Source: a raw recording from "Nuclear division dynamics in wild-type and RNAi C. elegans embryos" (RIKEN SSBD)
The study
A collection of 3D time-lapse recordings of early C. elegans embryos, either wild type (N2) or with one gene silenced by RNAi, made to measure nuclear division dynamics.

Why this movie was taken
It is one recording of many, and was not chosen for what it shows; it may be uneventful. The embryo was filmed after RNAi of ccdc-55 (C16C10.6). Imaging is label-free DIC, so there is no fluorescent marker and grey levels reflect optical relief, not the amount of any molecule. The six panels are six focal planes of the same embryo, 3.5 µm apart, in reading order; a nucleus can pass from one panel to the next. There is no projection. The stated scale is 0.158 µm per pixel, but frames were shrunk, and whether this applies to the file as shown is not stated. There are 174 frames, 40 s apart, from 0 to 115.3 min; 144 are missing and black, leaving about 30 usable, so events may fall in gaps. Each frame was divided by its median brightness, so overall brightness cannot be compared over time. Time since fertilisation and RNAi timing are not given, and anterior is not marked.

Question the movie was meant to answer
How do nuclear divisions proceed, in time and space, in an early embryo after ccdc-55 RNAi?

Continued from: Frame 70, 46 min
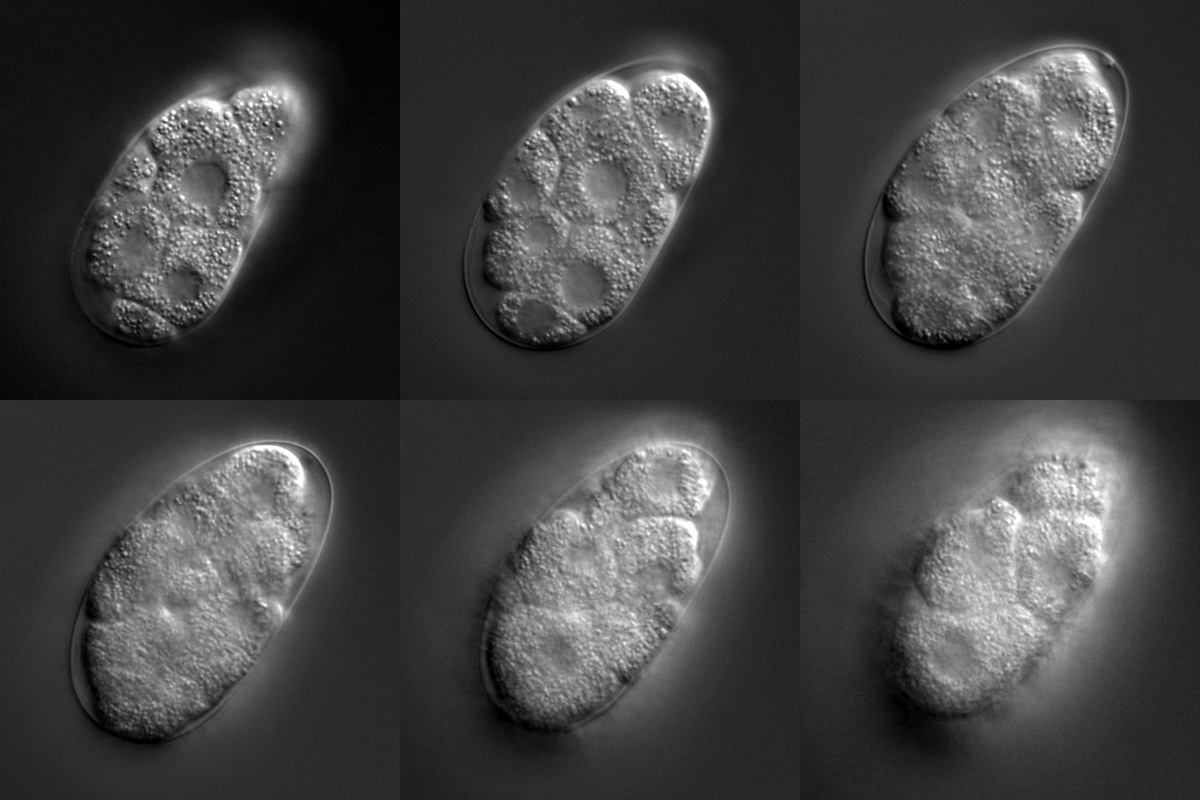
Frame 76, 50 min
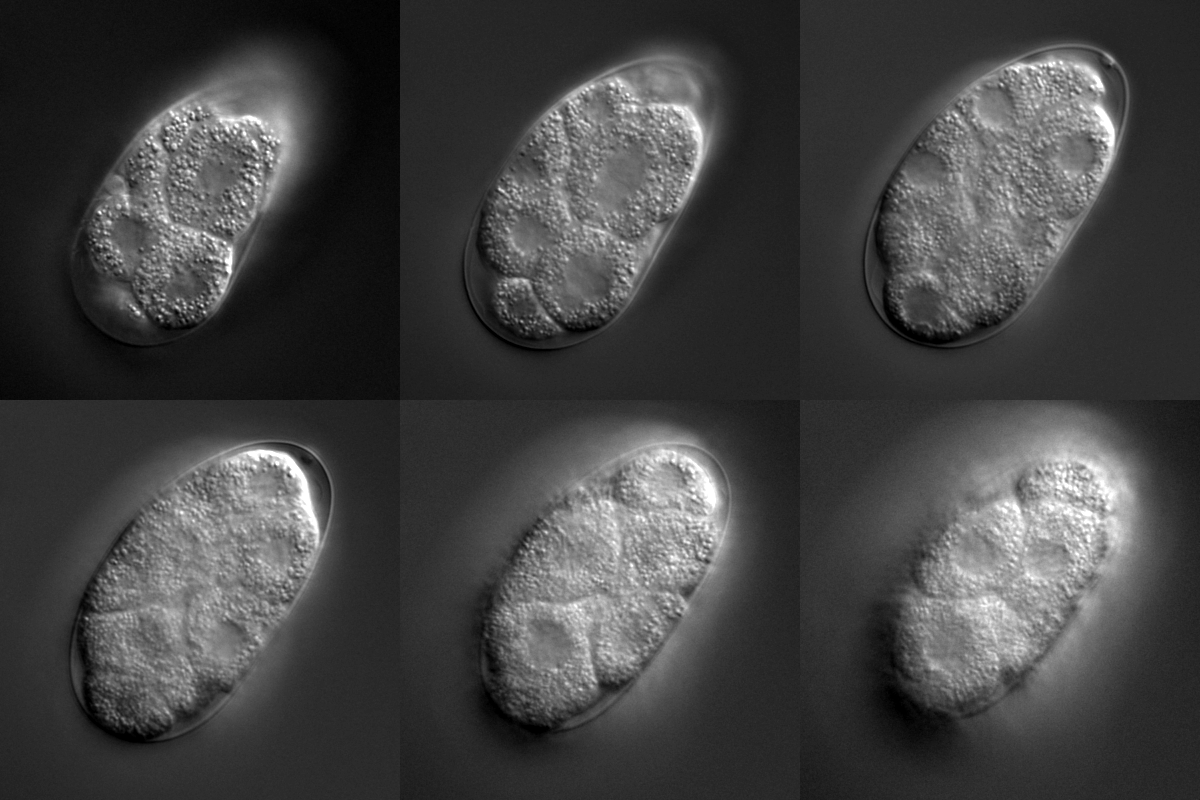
MS and E have now entered mitosis, following the AB cells. At 47 min both still had large, smooth nuclei. By 50 min, MS holds a wider, ragged yolk-poor area stretched roughly along the embryo's length, and E's clearing has also lost its crisp rim. Nuclear envelopes have probably broken down and spindles are assembling, but neither cell has a furrow. MS looks slightly further along; in wild type it also divides just before E.

C and P3 lag behind. C keeps a large nucleus, now within clear boundaries in the far planes, and P3 a smaller round one. Several AB descendants have rounder, sharper nuclei, consistent with interphase.

The cells have also shifted: MS fills more of the near planes, while an anterior AB nucleus and P3 have sunk deeper, leaving gaps under the shell. Rolling or local repacking could explain this. After ccdc-55 RNAi, the sequence AB, then MS and E, then C and P3 still appears intact.

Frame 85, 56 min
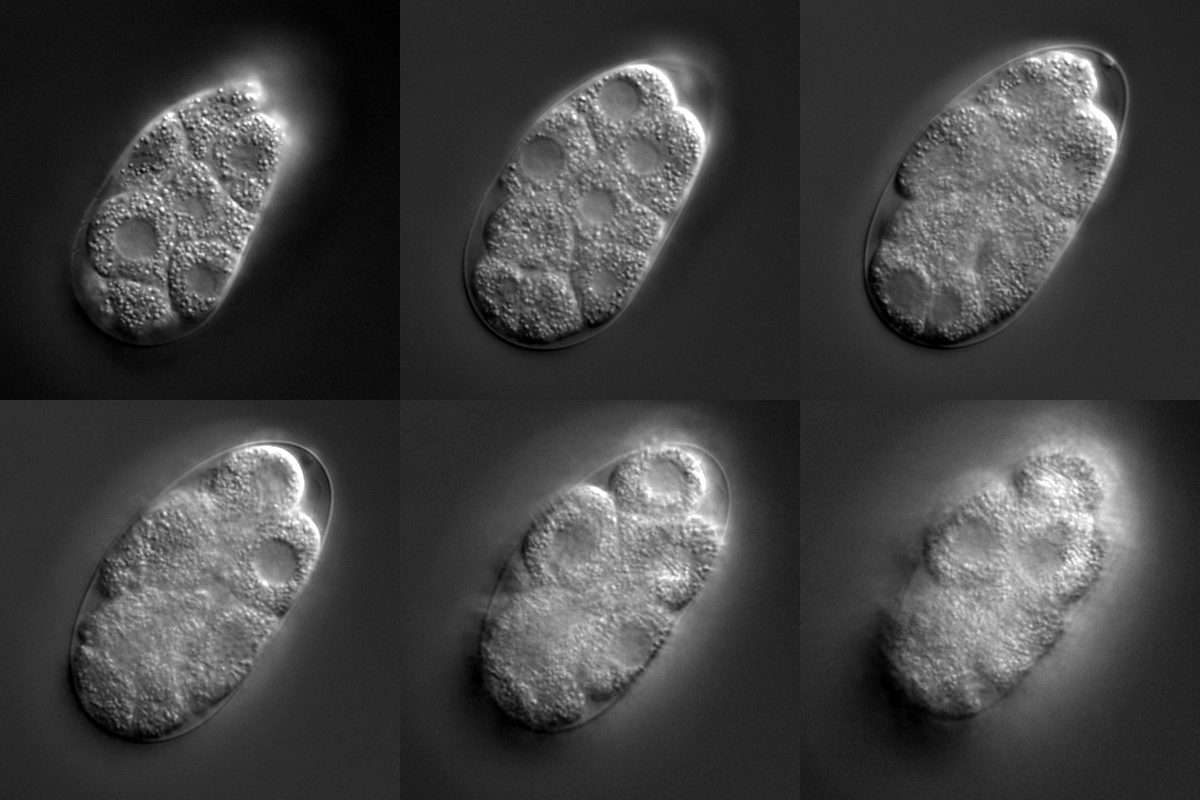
MS and E have most likely divided, bringing the embryo to about fourteen cells, and C has probably entered mitosis. Where MS held one wide, ragged clearing at 50 min, two smooth, round nuclei now lie in separate territories, one anterior to the other. MS therefore segregated its chromosomes roughly along the embryo's length, and its daughters have rebuilt their nuclear envelopes. E's former place holds a smaller cell with a re-formed nucleus.

E's second daughter is less certain. Two nuclei now lie side by side at the posterior end, with a boundary between them in the third plane. They are probably P3 and an E daughter, but an early P3 division would look similar.

C's defined nucleus has given way to a broad, ill-defined yolk-poor region in the far planes, suggesting envelope breakdown. Several AB descendants have larger, crisper nuclei, consistent with interphase or early prophase before their next round. Division after ccdc-55 RNAi thus continues in a broadly wild-type order.

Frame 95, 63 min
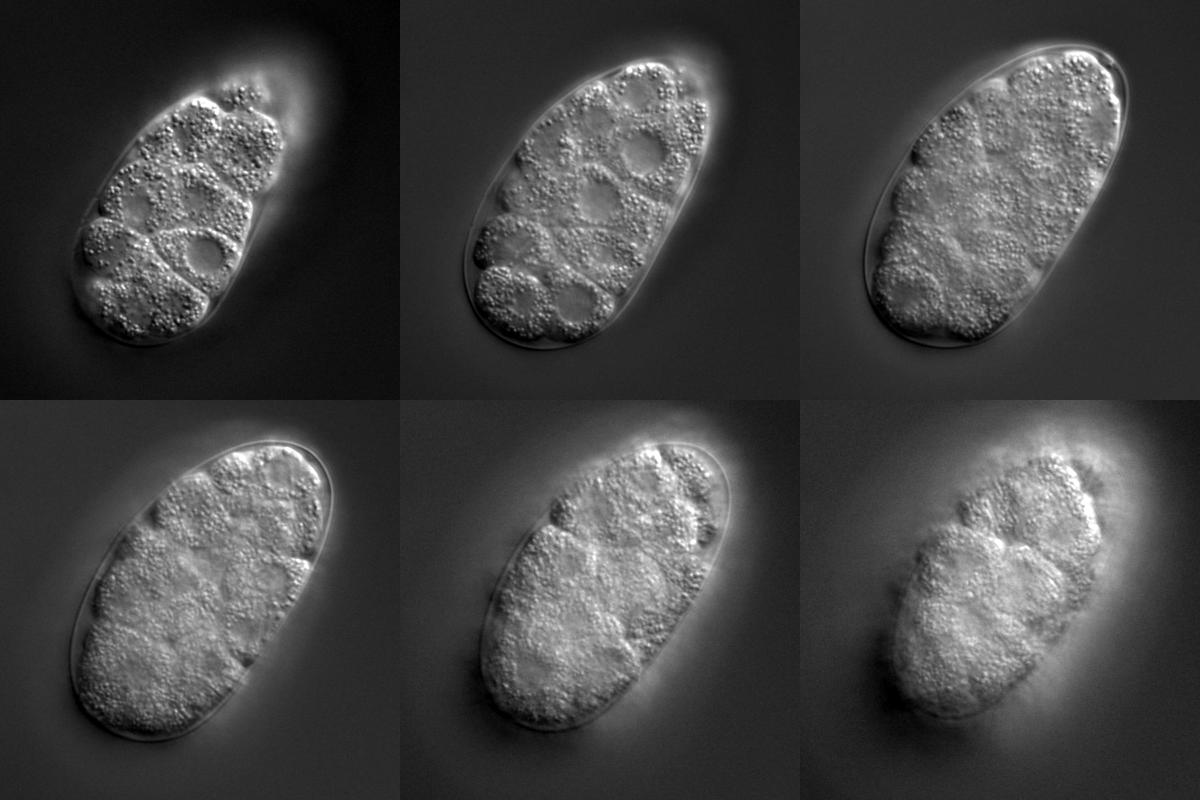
The AB descendants have gone through most or all of their fourth round of division, so the embryo is moving from about fourteen cells toward the mid-twenties, although not all can be counted. On the near flank opposite MS and E, the AB cell with a large nucleus at 56 min has been replaced by smaller cells with fainter clearings. Farther from the near surface, two crisp AB nuclei have also given way to smaller or ill-defined clearings and new boundaries. AB-derived cells now fill the former anterior gap, probably through both division and repacking. The mitoses themselves were not seen.

The presumed MS and E daughters keep large, smooth nuclei, so AB cells still lead. The two posterior nuclei have moved toward the near planes, and one has enlarged, favouring an E daughter beside P3, although P3 division remains possible. C's division is unresolved. This round follows the last by roughly 10–19 min, showing no arrest after ccdc-55 RNAi, but too loosely timed to exclude slowing.

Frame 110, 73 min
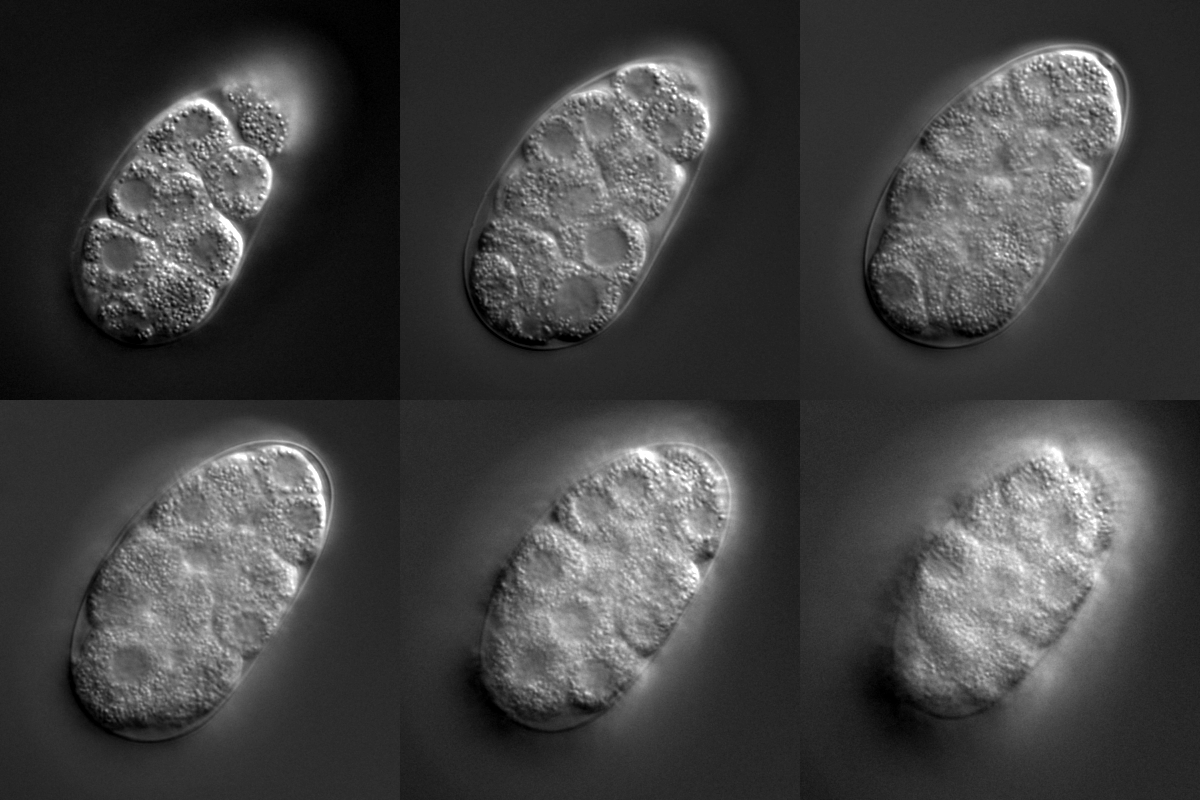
The MS daughters have now probably divided while the two E daughters stay in interphase, a separation that marks the onset of gastrulation in wild type. Both presumed MS daughters kept large nuclei through 68 min; by 73 min these are gone, and smaller cells with new boundaries occupy that flank, including a rounded one with a re-formed nucleus. The mitoses themselves fell in the gap.

The two presumed E nuclei remain large and smooth. The more anterior one was sharpest in the first plane at 63 min but in the second from 66 min. This could be the start of ingression, which in other work is driven by apical actomyosin contraction, but neighbouring cells are not seen closing over it, so repacking would also explain it.

At the posterior end, a small bounded cell appears by 66 min beside another nucleus, suggesting that P3 has divided into P4 and D. AB nuclei have become rounder since 63 min, confirming return to interphase. After ccdc-55 RNAi, lineage-specific cycle lengths still seem to diverge.

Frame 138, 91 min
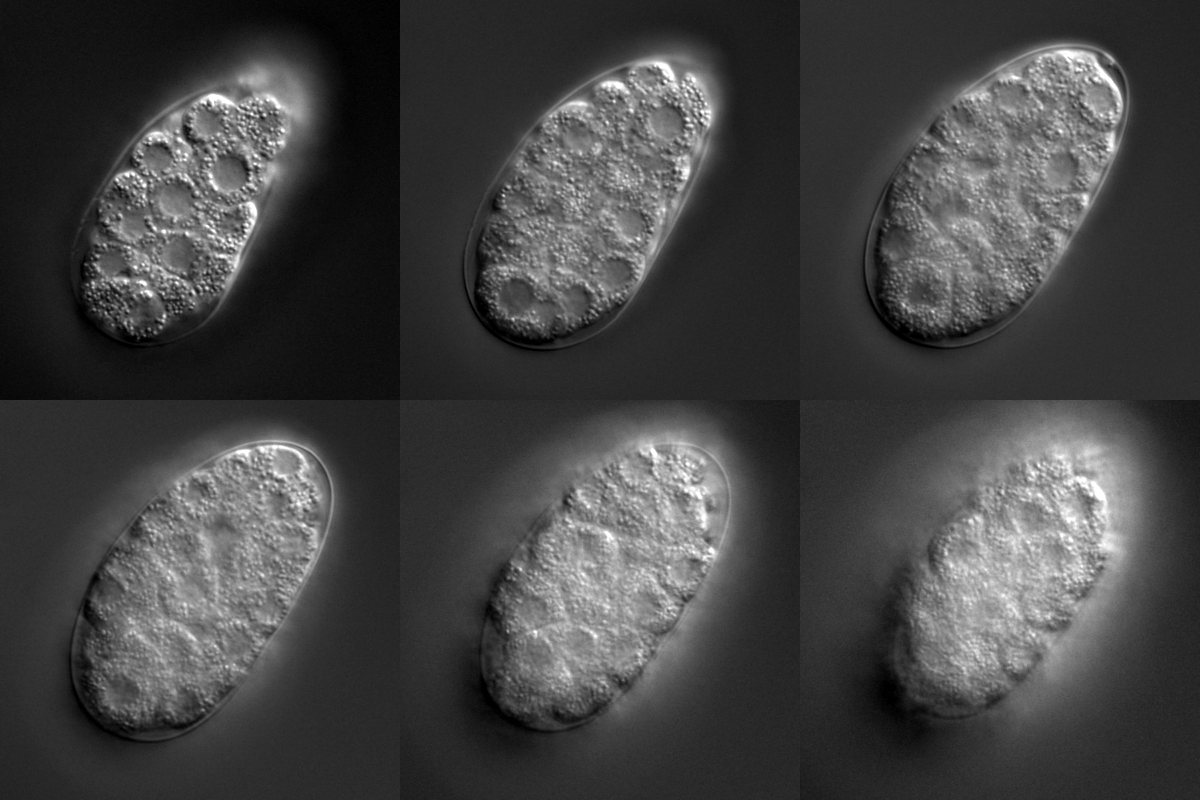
The embryo has gone through another round of cleavage, unseen in the 18 min gap, and most surface cells are back in interphase. The near plane now holds about eight small cells with round nuclei, most of them crisp, where fewer, larger cells lay at 73 min. Smaller nuclei also crowd the periphery in deeper planes. Most AB descendants have probably completed their fifth round, putting the embryo at roughly 40–50 cells, though they cannot be counted.

The two large E nuclei no longer stand out in the second plane. Smaller cells lie at and above their former positions, as expected if E cells moved inward and neighbours closed over them. This strengthens the case for gastrulation, but E-cell division or repacking could look the same.

The clefts on the MS flank have filled, giving a more continuous surface. At the posterior end, one cell keeps a large nucleus, as a slow-cycling P4 might, but its lineage is uncertain. After ccdc-55 RNAi, proliferation and packing continue without evident arrest.

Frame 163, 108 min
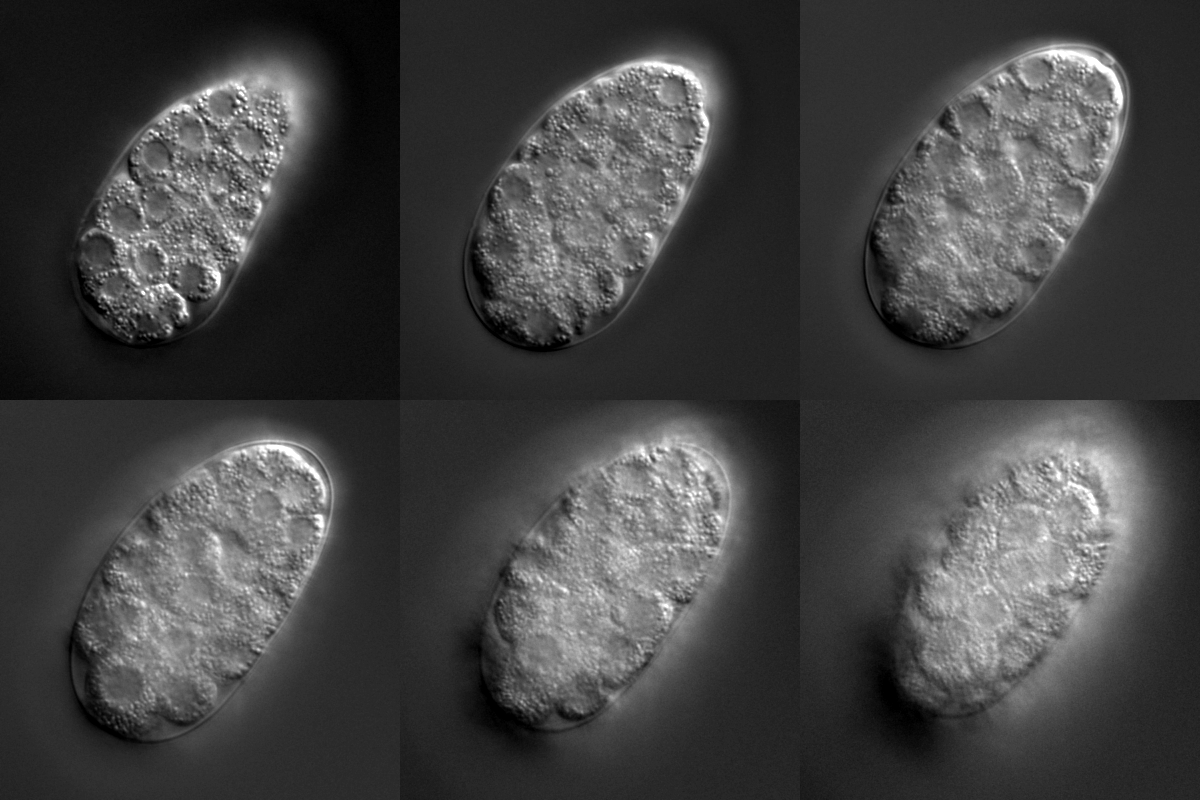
Cells on the near flank have gone through another mitosis, and its entry is visible. At 91 min two neighbouring cells there, at positions that fit MS granddaughters, had large, crisp nuclei. By 95 min the more anterior one had become a wide, ragged, yolk-poor area, and by 97–98 min the other had too, while nuclei around them stayed round. Nuclear envelopes therefore broke down about 2–3 min apart, a local asynchrony between neighbours. Their cleavage fell in the gap from 98 to 108 min.

At 108 min most surface cells are in interphase. The near plane holds about ten or eleven nuclei, mostly round and smaller than the largest at 91 min, as expected when cleavage partitions a fixed volume without growth. There is no clean doubling, so a complete further AB round is not established; inward movement and shifts between focal planes also affect the count.

Deeper, smooth boundaries outline cells around pale nuclei in the third and fourth planes. These could be ingressed E or MS descendants, but their lineages cannot be followed. The large posterior nucleus was still in the second plane at 98 min; at 108 min a bulging posterior cell in the fourth plane holds a large smooth nucleus, beside a second bulging cell across a notch. Displacement is therefore at least as likely as division, and P4 division is not established. After ccdc-55 RNAi, cleavage evidently continues.

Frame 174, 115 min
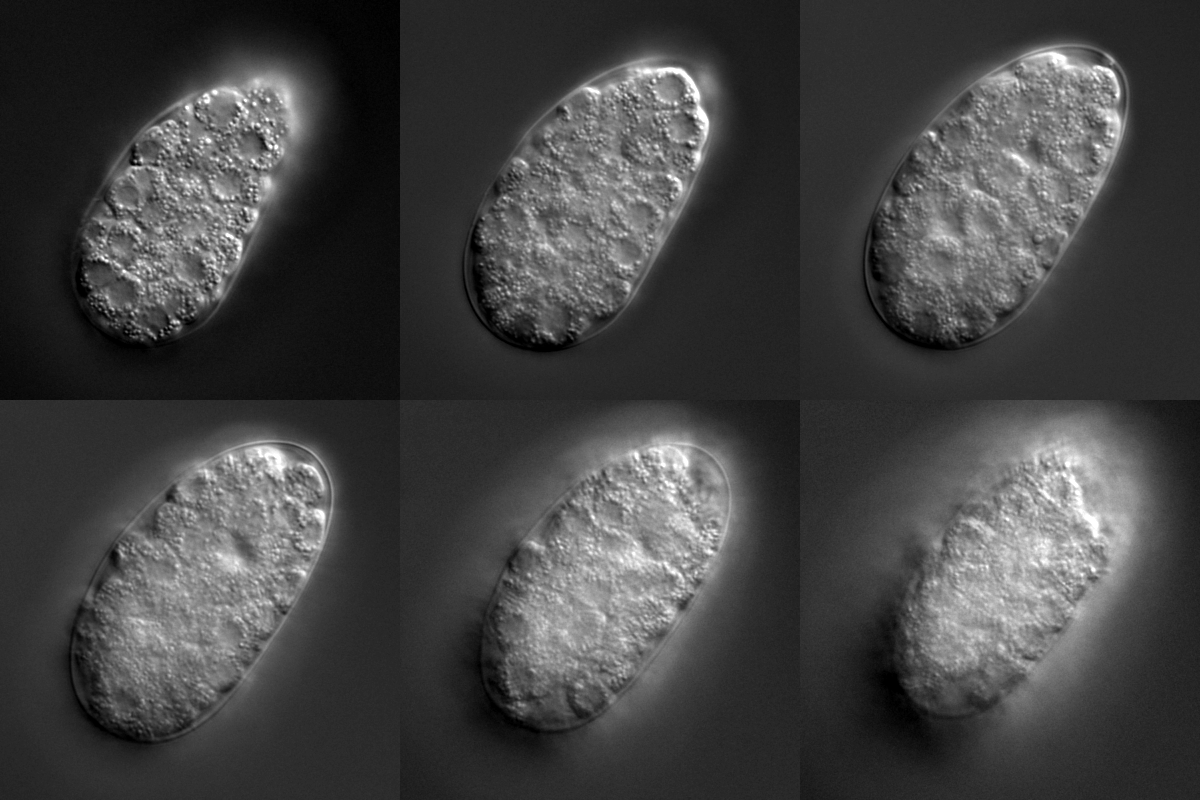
Most surface cells are in interphase, and some have probably just divided again. The near plane still holds about ten nuclei, much as at 108 min, but most are smaller, with at least one close-set pair separated by a fresh-looking boundary near the posterior end. At the anterior flank, small rounded lobes now bulge into the space under the shell in the fourth plane. Together these fit a mitotic round completed by some cells in the unseen 7 min, although no spindle or furrow is resolved and shifts of focus could also make nuclei look smaller.

The posterior notch has closed in the fourth plane, leaving a smoother outline, and the large nucleus there is no longer seen; one small rounded cell remains visible in the fifth plane. Repacking or division of the posterior cells would fit. Pale interior nuclei and boundaries have become less distinct in deeper planes, but curved boundaries persist in the third, so internal cell fates stay unresolved.

By the recording's end, ccdc-55 RNAi has caused no evident early arrest, loss of size asymmetry or reversal of the main division order. Sparse sampling leaves modest timing defects possible.

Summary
The C. elegans embryo turns one large, yolk-rich egg into many small cells without growing. Spindles segregate chromosomes and place furrows, while lineage-specific cycle lengths set the order. The zygote probably held a spindle along its long axis at 0 min and had cleaved unequally by 4 min, giving a larger AB and a smaller P1, named by position and size. Both were still in interphase at 13 min, and four cells were present by 28 min. ABa and ABp divided around 28–32 min, EMS between 33 and 37 min, and P2 was cleaving unequally at 38 min. AB-derived cells divided again around 44–46 min. MS and E entered mitosis near 50 min, and MS had divided by 56 min. Further AB cleavage had occurred by 63 min, and the MS daughters probably divided between 68 and 73 min while the presumed E daughters stayed in interphase. Nuclei became smaller and more numerous by 91 min. Two near-flank cells, possibly MS granddaughters, entered mitosis in turn at 95–98 min. At 115 min most surface cells were in interphase, some probably just divided, and lineages could no longer be followed.

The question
The movie answers partly. After ccdc-55 RNAi, nuclear divisions proceed in asynchronous waves: AB daughters before EMS, then P2 (28–38 min); AB descendants before MS and E (44–56 min); and probably MS daughters before E daughters (73 min). The first cleavage (4 min) and P2 cleavage (38 min) remain unequal. EMS and MS divide roughly along the long axis, whereas one AB cell divided nearly 60° from it (46 min). Timed from the first furrow, the AB, EMS and MS mitoses up to 73 min fall within about 2 min of one wild-type recording from the same collection, while a second wild-type embryo took about 5 min longer to reach the AB daughters' mitosis. So no arrest or large delay is evident. Many mitoses fall in gaps, especially at 13–28, 73–91 and 98–108 min, so precise durations and late positions are lost. With so few embryos compared, unknown temperatures and no proof of knockdown, a small timing defect or a dispensable role for ccdc-55 cannot be concluded.

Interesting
1. The embryo rolled and slid inside its shell as the AB cells divided (29–32 min), and far AB cells came to lie about 4–5 µm anterior to their near sisters. This could reflect spindle pushing plus the left-right skew that chiral actomyosin flows drive in wild-type AB cells [PMC7394549]. The movement is clear; its cause and handedness are uncertain. Filming with a known focal direction and labelled spindles and myosin would test it.

2. The presumed E nuclei stayed in interphase while MS daughters divided (73 min). By 91 min only smaller nuclei, about 5 rather than 7 µm across, lay near their former places. In wild type the E daughters cycle in 40–42 min against 22–24 min for the MS daughters, and ingress first [PMC4152275]. The observations fit that slowing and ingression, but division or repacking would also fit. My confidence is moderate for the delay and low for ingression. Histone and membrane markers plus an end-1 reporter would test both.

3. The space under the shell moved with the divisions: wide at the anterior end at 0 min, mostly posterior at 28 min, anterior again at 31–38 min, and largely filled later. The changes are clear; rounding at mitosis, sliding and looser packing between rounds could explain them. Volumetric membrane imaging would separate these, with untreated controls showing whether RNAi matters.

